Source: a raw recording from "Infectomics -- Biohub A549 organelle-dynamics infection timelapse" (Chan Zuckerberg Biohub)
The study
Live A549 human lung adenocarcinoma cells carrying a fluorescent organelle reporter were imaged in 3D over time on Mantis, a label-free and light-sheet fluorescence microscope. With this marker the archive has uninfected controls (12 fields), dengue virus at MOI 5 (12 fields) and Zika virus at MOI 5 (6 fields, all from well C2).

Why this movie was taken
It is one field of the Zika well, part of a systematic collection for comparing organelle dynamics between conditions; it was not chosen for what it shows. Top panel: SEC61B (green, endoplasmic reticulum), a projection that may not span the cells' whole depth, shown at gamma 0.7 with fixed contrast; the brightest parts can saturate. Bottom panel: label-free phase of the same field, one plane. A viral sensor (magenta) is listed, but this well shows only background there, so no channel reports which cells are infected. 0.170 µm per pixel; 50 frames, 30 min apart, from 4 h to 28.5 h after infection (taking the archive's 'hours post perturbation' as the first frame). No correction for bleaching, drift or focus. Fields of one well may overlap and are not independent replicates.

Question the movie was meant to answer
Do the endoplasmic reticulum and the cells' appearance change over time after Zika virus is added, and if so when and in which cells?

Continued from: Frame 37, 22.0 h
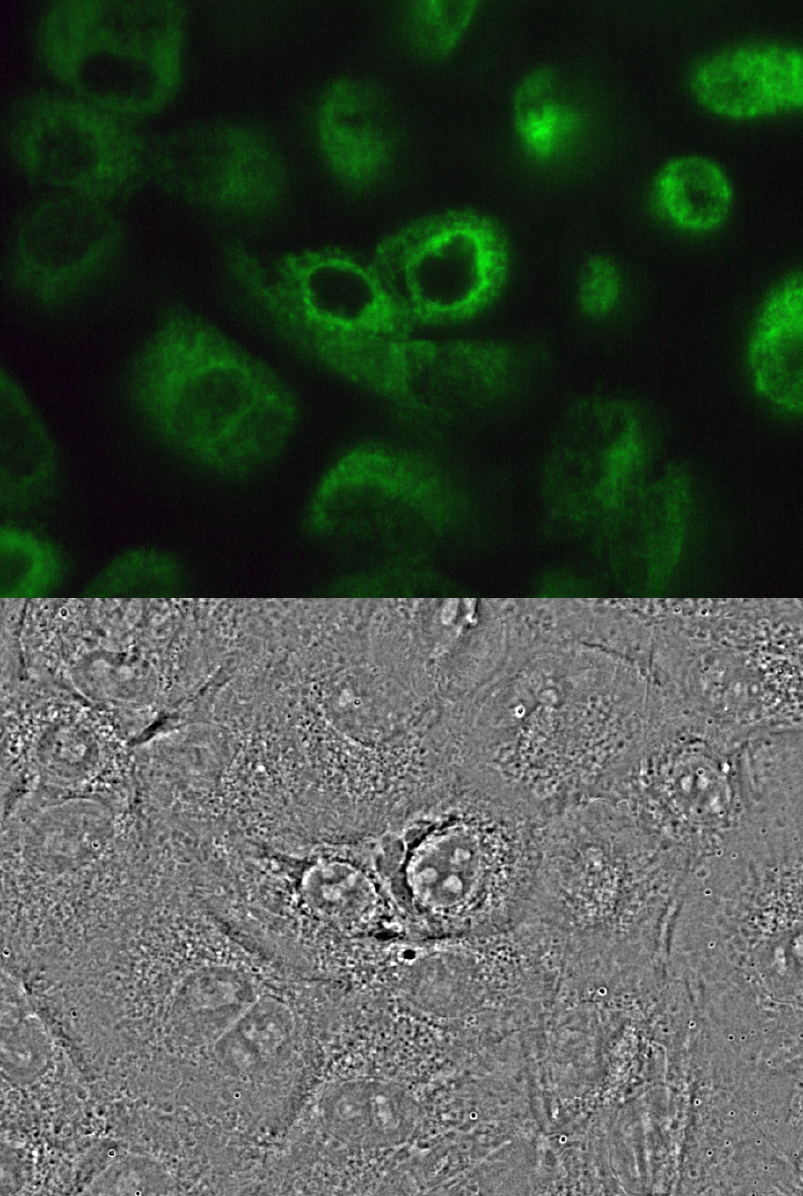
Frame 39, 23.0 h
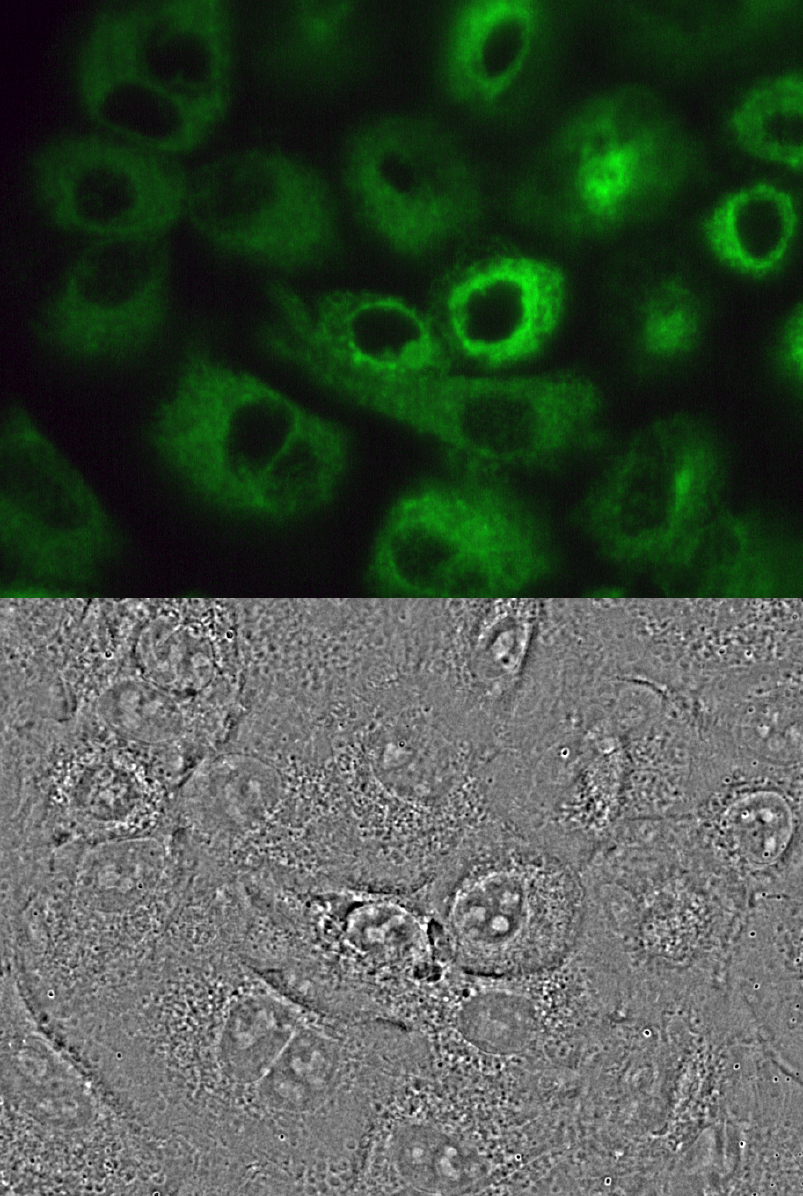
The right-hand daughter has returned to interphase with a closed nuclear envelope. At 22.5 h SEC61B shows a filled disc, probably ER above its nucleus; by 23.0 h it forms a continuous ring around a smooth oval nucleus with nucleoli, as a lower section also brings nuclei and broad ER back in its neighbours.

The two bright central daughters part ways. The right one relaxes: its dark, contracted border loosens by 22.5 h, and by 23.0 h it has a broad granular margin around an intact nucleus. Its contraction was therefore reversible and unlikely to be early death. The left one stays drawn in, and part of its ER is gathering. The even patch beside its nucleus enlarges through 22.5 and 23.0 h to roughly 5 µm across and about twice as bright as its other perinuclear ER, although the section moves. This is a local accumulation of ER membrane, the first change here that neither division nor section level readily explains. A viral replication site or a stack of smooth ER would fit.

In the large upper cell's lower daughter and in the lower-right cell, dense juxtanuclear ER persists despite the section shifts, so it is real; but both have held it since mitosis, so it does not date a viral change. No Zika effect is established.

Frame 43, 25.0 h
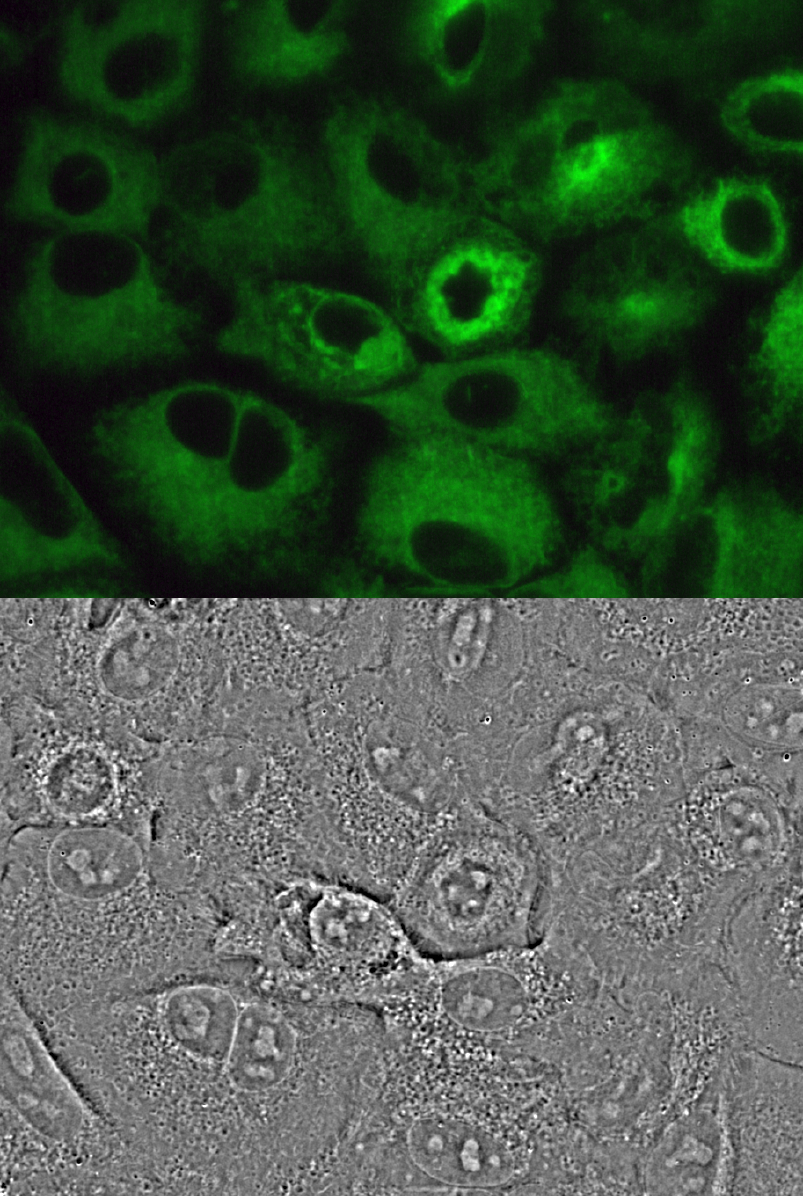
The right bright central daughter is changing the shape of its nucleus. Its outline, nearly oval with a notch at 23.0 h, becomes scalloped by 24.0 h and a smaller, star-shaped clear zone by 25.0 h, falling from about 80 to 60 µm² in section, with dense SEC61B-bearing ER filling the indentations. This ER forms a thick ring set off from a thin, granule-poor outer rim. Neighbouring nuclei sharpen with smooth outlines as the section moves down, so section level alone is an unlikely cause, though a lower cut through this tall cell could contribute. Nucleoli persist and the cell has not rounded, making mitosis unlikely so far. Cytoskeletal forces, nuclear volume loss or expanding perinuclear ER could fold the envelope.

The left daughter stays contracted. Its smooth ER patch is now 25–30 µm², bulging against the nucleus while the ER elsewhere is coarser. In glioblastoma cells, Zika gathers SEC61B-labelled central ER into a dense crescent that overlaps viral double-stranded RNA (PMC7708840), so both sisters are candidates for viral remodelling. Overproduced ER membrane proteins can also stack smooth ER (PMC8430881), and these are bright reporter cells, so infection remains unproven.

The probable binucleate cell's nuclei share one thin SEC61B-lined partition within continuous ER, further favouring binucleation.

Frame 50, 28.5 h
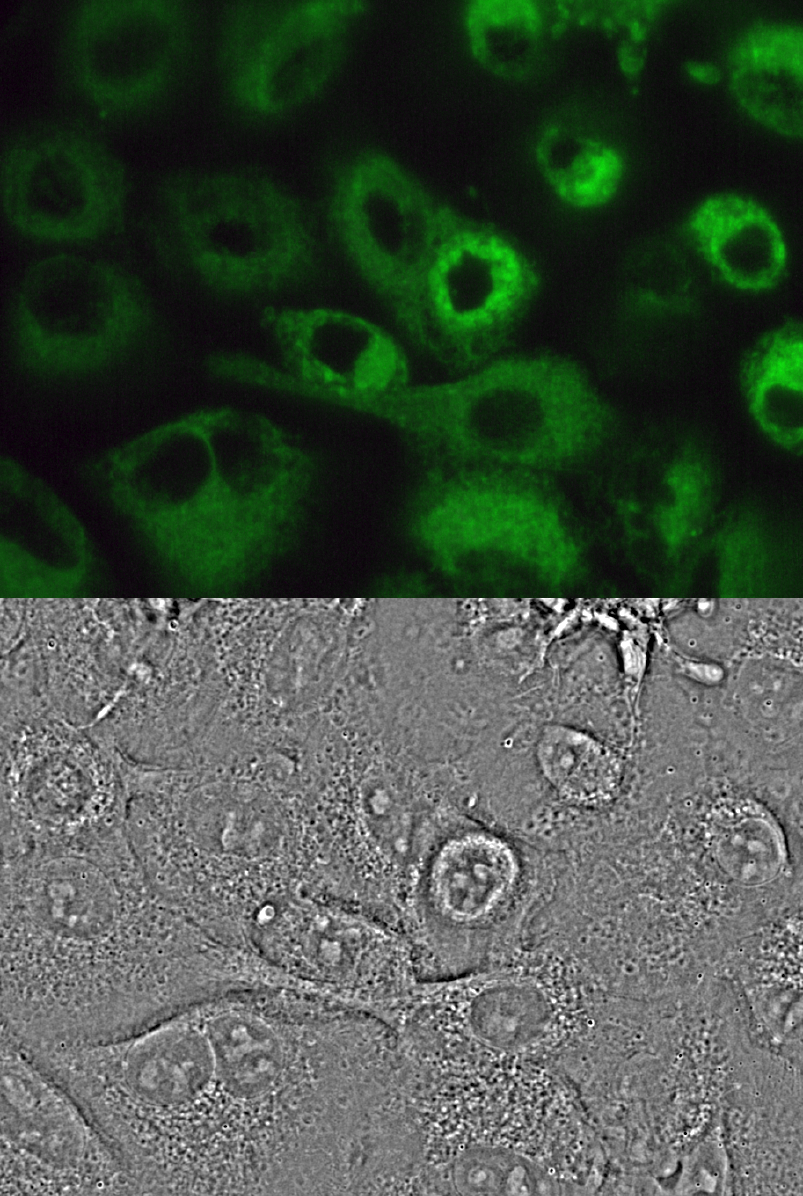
Cells here are still dividing at the end, while a neighbour dies. A cell at the right edge draws in by 27.0 h to a smooth-edged body with no nuclear outline, its SEC61B in curled strands. At 27.5 h the ER surrounds a narrow, bar-shaped clear zone, as around a metaphase plate or separating chromosomes, and by 28.0 h an ER-lined nucleus reappears with dense ER on one side. This is mitosis, although its sister lies outside the field.

A cell at the upper right edge is probably dying: refractile blebs appear there at 26.0 h, and by 27.0 h SEC61B lies in scattered round fragments rather than a network. By 28.5 h the blebs have become elongated processes. Apoptotic fragmentation fits, but much of the cell lies outside the field and its cause is unknown.

The bright central daughters survive. The right one keeps nucleoli and dense perinuclear ER, but its nucleus is star-shaped when neighbours show lower sections and rounder in higher ones, so the folds are probably real but deepest near the base. The left one's contracted margin relaxes by 28.5 h, while its smooth ER patch persists, evener in texture and about 35 µm² at most levels. These sisters are the best candidates for Zika remodelling, but without an infection signal, stacked smooth ER from the reporter or stress remains possible.

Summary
The ER of these A549 cells is one continuous membrane, marked by SEC61B from nuclear envelope to peripheral tubules. The movie mostly shows it being remodelled by the cell cycle. Seven well-seen mitoses begin between about 8.5 and 20.5 h, one more is cut by the lower left edge at 13.5–14.5 h, and another by the right edge at 27.0–28.0 h. Cells round up on retraction fibres, their nuclear outlines disappear, and ER gathers around ER-free patches (10.0 h). Daughters generally flatten and rebuild ER-lined nuclei within about an hour, often with dense ER on one side that can last for many hours. One division, at 13.0–13.5 h, probably failed in cytokinesis, leaving two nuclei in one ER mass from about 15–16 to 28.5 h.

Repeated losses and returns of peripheral ER in flat cells follow shifts of the optical section, not collapse; the uninfected fields lose and regain ER at the same times (17.0 and 22.5 h). The change least explained by division or section is in two sisters, the bright central daughters. They contract from 20.0 h and later relax. A smooth ER patch grows beside the left one's nucleus from 22.0 h, and the right one's nucleus becomes scalloped inside a ring of dense ER from 24.0 h. A cell at the upper right edge fragments from 26.0–27.0 h, probably by apoptosis. Most cells remain spread and intact.

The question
Partly. ER and cell appearance do change, but this movie cannot assign the changes to Zika. Changes before about 20 h are largely explained by division, migration and section shifts (10.0 and 16.0 h frames). The best late candidates are the left central daughter's ER patch (22.0–28.5 h) and the right daughter's ER ring and folded nucleus (24.0–28.5 h). Dense juxtanuclear ER in the upper-right and lower-right cells is weaker evidence: both have held it since they divided, at about 12 and 17 h, and uninfected cells also keep broad, one-sided ER for hours after mitosis. In glioblastoma cells Zika gathers SEC61B-labelled central ER into a dense crescent overlapping viral double-stranded RNA (PMC7708840), so the sisters' ER would fit, but so would stress or smooth ER stacked by an overproduced membrane protein (PMC8430881). No clear large ER vacuoles or widespread death appear by 28.5 h. Without an infection signal, onset and affected cells remain unknown.

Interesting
1. The smooth ER patch may be a specific change. It grows from about 15 µm² at 22.0 h to about 35 µm² by 27.5–28.5 h and presses on the nucleus. Another field of the Zika well has a cell with a similar patch, small at 18.5 h and larger by 23–26 h. I saw none in three uninfected fields, where dense ER is broader and grainier. That it grows is fairly sure; that it is viral is not, as each condition is one well here. Staining for double-stranded RNA and viral proteins after live imaging, in infected and uninfected wells, would test it.

2. Sister cells share late changes. Both bright central daughters, born at 10.5 h, contract together and then carry dense perinuclear ER. They may have inherited infection, damage or high reporter expression. The pattern is fairly sure, the cause is not. Lineage tracking followed by viral staining, with uninfected sister pairs as controls, would test this.

3. Probable failed cytokinesis and several multilobed nuclei suggest imperfect division. Lobed nuclei at 4 h, and binucleate and multilobed cells in the uninfected fields, argue that this is typical of the line. Binucleation is likely, though apposed cells are not excluded; a Zika link is speculative. Counts in full 3D with membrane and DNA labels would show whether failures are more frequent after infection.

